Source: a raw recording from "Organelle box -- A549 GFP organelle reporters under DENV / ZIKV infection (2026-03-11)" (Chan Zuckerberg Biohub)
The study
Live A549 human lung adenocarcinoma cells, each well carrying one GFP-tagged organelle marker, were imaged in 3D every 6 h on a spinning-disk confocal, in two uninfected replicate wells, a Dengue-infected well and a Zika-infected well per marker. The collection allows organelle markers to be compared across these conditions.

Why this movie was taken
It is one of 9 Zika fields with this marker, all from well D4; fields of one well may overlap and are not independent replicates. Left panel: GFP-tagged RPL36, a ribosome marker, as a maximum projection that may not span the whole cell depth (gamma 0.7, fixed contrast, brightest parts can saturate). Right panel: label-free phase of the same field, one plane. There are 4 frames, at 0, 6, 12 and 18 h after the first frame; virus was added a few hours before filming, dose not given. Scale 0.353 µm per pixel. No channel shows which cells are infected. Cells can move, divide or detach unseen between frames; bleaching, drift and focus are not corrected. The field was not chosen for what it shows and may be uneventful.

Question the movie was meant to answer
Does the distribution or brightness of the RPL36 signal, or the cells' shape and number, change over 18 h in the Zika-infected well, and does any change differ from the uninfected and Dengue wells?

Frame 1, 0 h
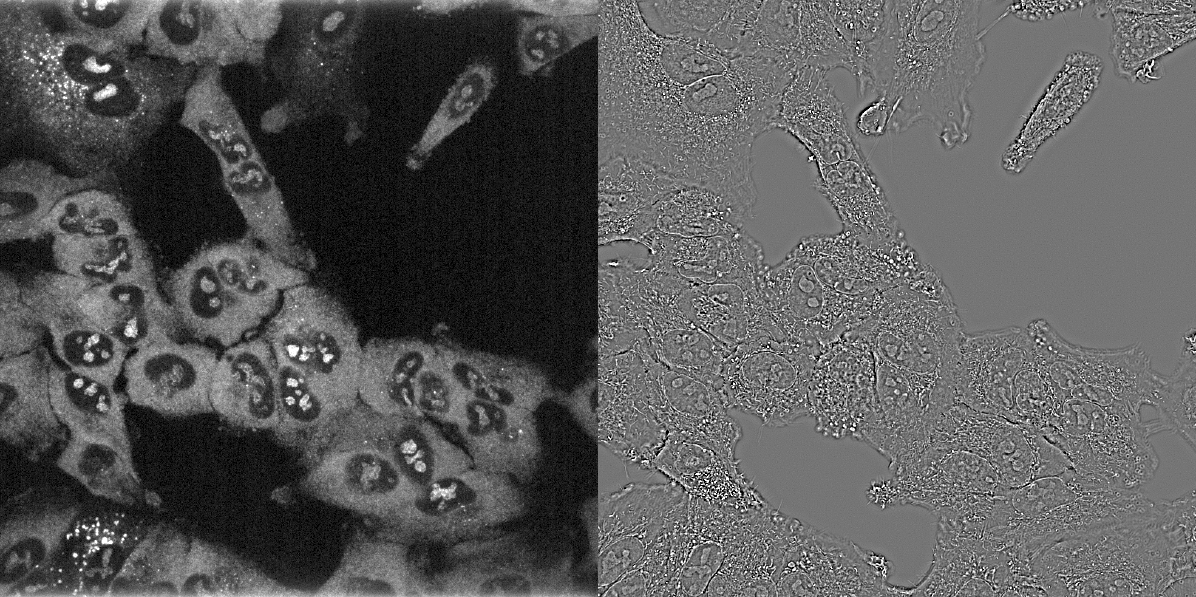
RPL36 is a protein of the large (60S) ribosomal subunit, so its GFP tag follows both ends of the ribosome's life. Cells make the protein in the cytoplasm, import it into the nucleus and assemble it with pre-rRNA in nucleoli, then export the new subunits for translation. This frame fits that cycle: the cytoplasm carries a diffuse ribosome signal, the nucleoplasm is dark because little RPL36 stays there, and nucleoli stand out within it.

Zika virus has a plus-strand RNA genome that host ribosomes must translate, largely at the ER. In other work, dengue and Zika repress host translation (PMC5225315) and Zika capsid expressed in neurons enters and disrupts nucleoli (PMC5709411), so ribosome supply, nucleolar form or cell survival might change here.

For now most A549 cells are spread and attached, with open gaps; one elongated cell lies alone, and another with two nuclei bridges the upper and central islands. Nucleoli already differ between neighbours, some compact and bright, others dim, branched or lobed, probably reflecting ribosome production, cell-cycle stage or tag expression. Nuclear shape varies too: several nuclei are lobed, and one in the central island already curves around coarsely granular cytoplasm. Two cells hold bright cytoplasmic puncta, perhaps lysosomes or aggregated protein. With virus added only hours ago and no infection marker, none of this can be assigned to Zika; it is the baseline.

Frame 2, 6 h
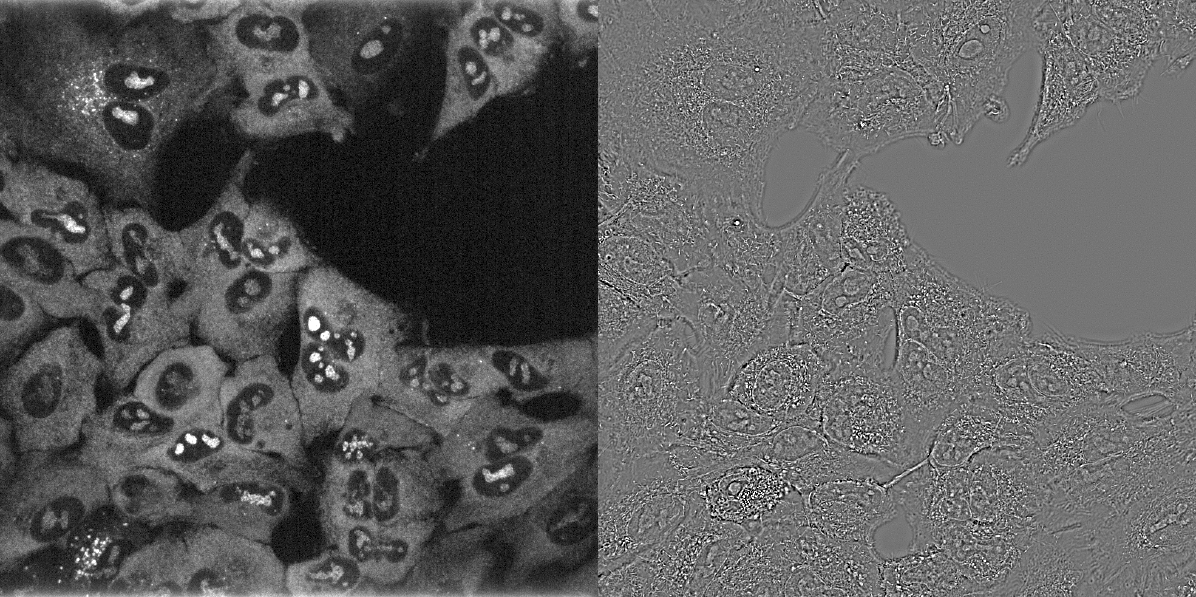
The A549 cells are behaving as a motile, spreading epithelium: they have moved into open space and the large lower gap has nearly closed, from about 1,700 to under 100 µm² of bare substrate. The bridge between the upper and central islands has instead thinned. Its two-nucleus elongated cell has gone from that position, probably withdrawn into the central island, where a cell now trails a tapered tail; a thin strand still links the islands and encloses a cell-free pocket. The lone elongated cell is no longer isolated; it has probably joined the upper group, where a cell with a similar tail now sits. More nuclei are in view. Near the closed gap some are paired or lobed, and one is dumbbell-shaped with a narrow waist, as incomplete separation after division could leave; migration and unseen divisions cannot be separated at 6 h spacing.

The ribosome pathway looks intact. RPL36 still fills the cytoplasm, leaves the nucleoplasm dark and concentrates in nucleoli. A few nucleoli are now very bright and rounded, while others are beaded or dim. Rounding can accompany reduced rRNA transcription, but this mixture existed at baseline and could reflect cell cycle or tag expression. The same two cells remain punctate, so that state lasts for hours, though single puncta may turn over. Widespread rounding or loss of cells is absent, so no Zika effect is evident yet.

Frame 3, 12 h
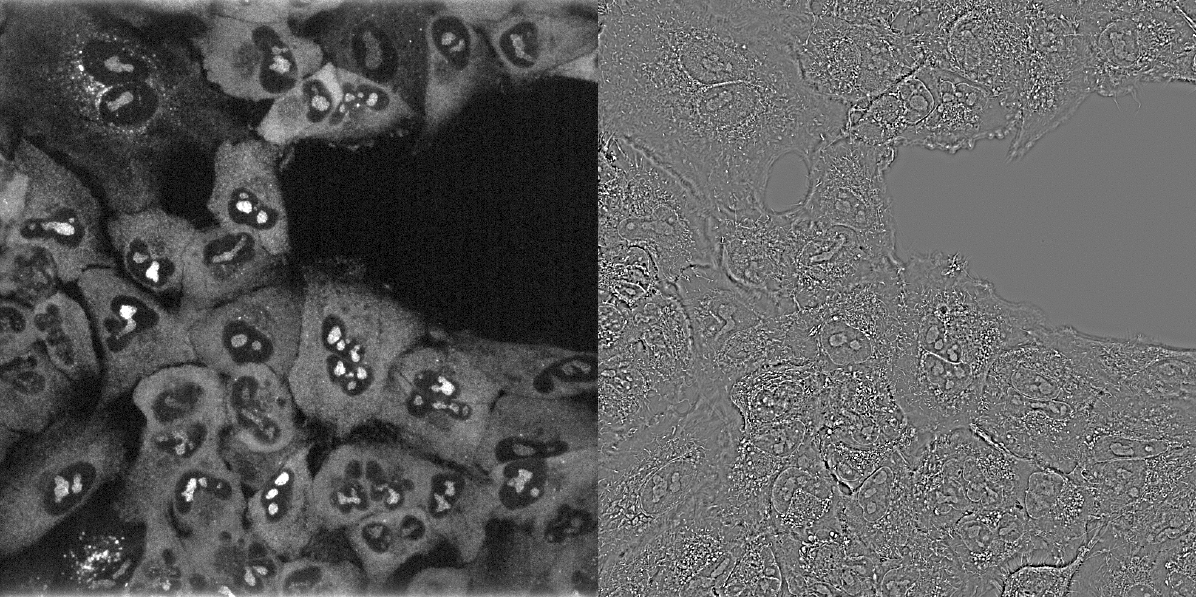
The A549 cells keep migrating and have rebuilt the bridge between islands: a central-island cell now stands upright against the upper group, and the enclosed pocket on its left has shrunk to a small oval, about a third of its area at 6 h. The large gap stays open, narrowing only slightly. The remnant of the lower gap has closed and the cells there look more crowded, but migration and unseen division cannot be separated.

Ribosome assembly probably continues, since RPL36 remains in nucleoli and cytoplasm without general dimming. Nucleoli stay mixed: several compact and bright, others elongated or dim.

Several nuclei are notched or lobed, and a few cells have a rounded, ribosome-poor patch beside the nucleus, clearest in an upper-group cell whose nucleus is kidney-shaped around it. Some lower cells contain several rounded dark areas that could be nuclear lobes or vacuoles. In other work, Zika replaces stacked rough ER beside the nucleus with a rounded mass of smooth, convoluted tubules (PMC7708840), which would hold few ribosomes, so early infection is possible. However, lobed nuclei are common in uninfected wells, one nucleus here curved around granular cytoplasm from the first frame, and Golgi, crowding or multinucleation could explain the rest. Widespread cell death is absent.

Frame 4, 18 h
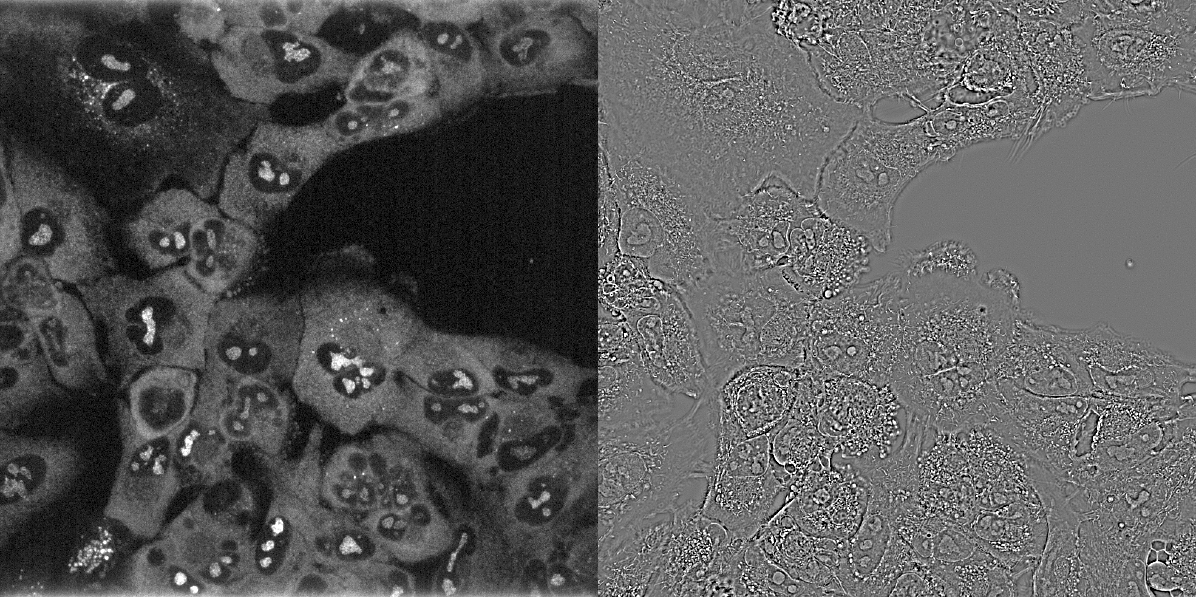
The A549 sheet is still remodelling, but several cells now look stressed. The upright cell joins the upper group along a smooth edge facing the large gap. The old oval pocket beside it has closed, and another lies higher, between this cell and the upper group.

The central-island neighbour that had a rod-shaped nucleolus has probably contracted: in its place lies a compact, coarsely granular cell fringed by small fragments or retraction fibres, its nucleus lobed and bent around mottled cytoplasm. A nearby nucleus and the kidney-shaped one in the upper group also curve around rounded, uneven zones. At the lower edge one cell has filled with large, clear, tightly packed vacuoles. In the upper group the large nucleus of a flat, dim cell is no longer seen; its place holds little RPL36 and a blurred, bubbly body, so that cell has probably swollen and died or lifted out of the imaged depth.

In other work, Zika causes ER-derived vacuoles and a paraptosis-like death (PMC6971992), and infected A549 cells begin rounding at about 24 h (PMC9431523). These changes fit that onset, but crowding or general stress remain possible.

The central binucleate cell with bright nucleoli has gained about ten fine RPL36 puncta beside its nuclei, possibly lysosomes or stress-related aggregates. RPL36 still marks nucleoli and cytoplasm elsewhere, so ribosome supply has not collapsed, and mass cell death is absent.

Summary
RPL36 joins large ribosomal subunits in the nucleolus and works with them in the cytoplasm, so its tag reports both ribosome assembly and the translating pool. Most cells kept this nucleolar and cytoplasmic pattern for all 18 h, although the frames cannot measure assembly rate or translation. At 0 h the A549 cells formed spread islands with open gaps, two of them joined by an elongated two-nucleus cell. By 6 h they had filled most of the lower gap while that bridge thinned to a strand; by 12–18 h an upright cell rejoined the central and upper groups, while the largest gap narrowed but stayed open. More nuclei came into view, but no division was caught.

Lobed nuclei, and one nucleus curved around granular cytoplasm, were present from the start. At 12 h, and more clearly at 18 h, further nuclei curved around rounded, ribosome-poor cytoplasm, and by 18 h several cells were compact and granular, one was packed with clear vacuoles, and one flat cell had lost most of its signal from the imaged depth. Zika could produce this, since in other work it builds a rounded mass of smooth ER beside the nucleus (PMC7708840) and causes ER vacuoles (PMC6971992); Golgi, crowding, multinucleation or stress could too. Most cells remained attached and spread.

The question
Partly. RPL36 distribution shows no field-wide change: nucleoli and cytoplasm stay labelled, with bright and dim nucleoli mixed from the start. Median cell brightness ends roughly a tenth below its start, after a small rise at 6 h. One uninfected field fell about as much and the other rose, so this is not a Zika effect. Cell shape does change: cover of the field rises from about 78% to 87%, fastest in the first 6 h, and some cells contract by 18 h. Cover also rises in both uninfected fields and the Dengue field examined, so spreading is not a response to Zika. Cell number appears to rise, but migration and division are not separable. Lobed nuclei and multinucleate cells also occur without infection. The likeliest difference is late: vacuole-packed cells appear at 18 h here and, more strikingly, in another field of the same Zika well, and none was seen by eye in the two uninfected fields or one Dengue field. That is one Zika well and few fields, so it is a lead rather than a result, and without an infection marker no altered cell can be called infected.

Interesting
1. In the large binucleate upper cell, RPL36 puncta form a broad cloud on one side of the nuclei at 0 h and draw in over the movie: their median distance from the nearest nucleus centre falls from about 20 to 14 µm, while a few stay far out. Lysosomes carrying tagged protein may have moved inward, as they do in starvation, or the outer puncta may have dimmed, since fewer are detected each time. Confidence in the redistribution is moderate; its cause is a guess. Test with LysoTracker, LAMP1 and an autophagy inhibitor.

2. A compact lower-left cell at 18 h has a cytoplasmic rim around a nucleus without bright nucleoli. A cell with the same dim nucleolus sits in nearly the same place in all four frames, so it is probably one cell that compacts while its nucleolus stays weak. That argues against entry into mitosis and against a late loss caused by infection; low ribosome production or a long-standing nucleolar difference is likelier. Test with faster imaging, fibrillarin, nascent-RNA labelling and viral antigen.

3. A lower cell contains many rounded dark compartments at 12 and 18 h, some holding nucleolus-like RPL36 spots. At 6 h the same area held paired, lobed and dumbbell-shaped nuclei, so it is probably multinucleate or has a fragmented nucleus after failed division or fusion; vacuoles may contribute. An uninfected field also has a cell with many nuclear lobes, so infection is not needed. Confidence is moderate. Test with DNA, lamin and membrane labels, comparing frequency with uninfected wells.

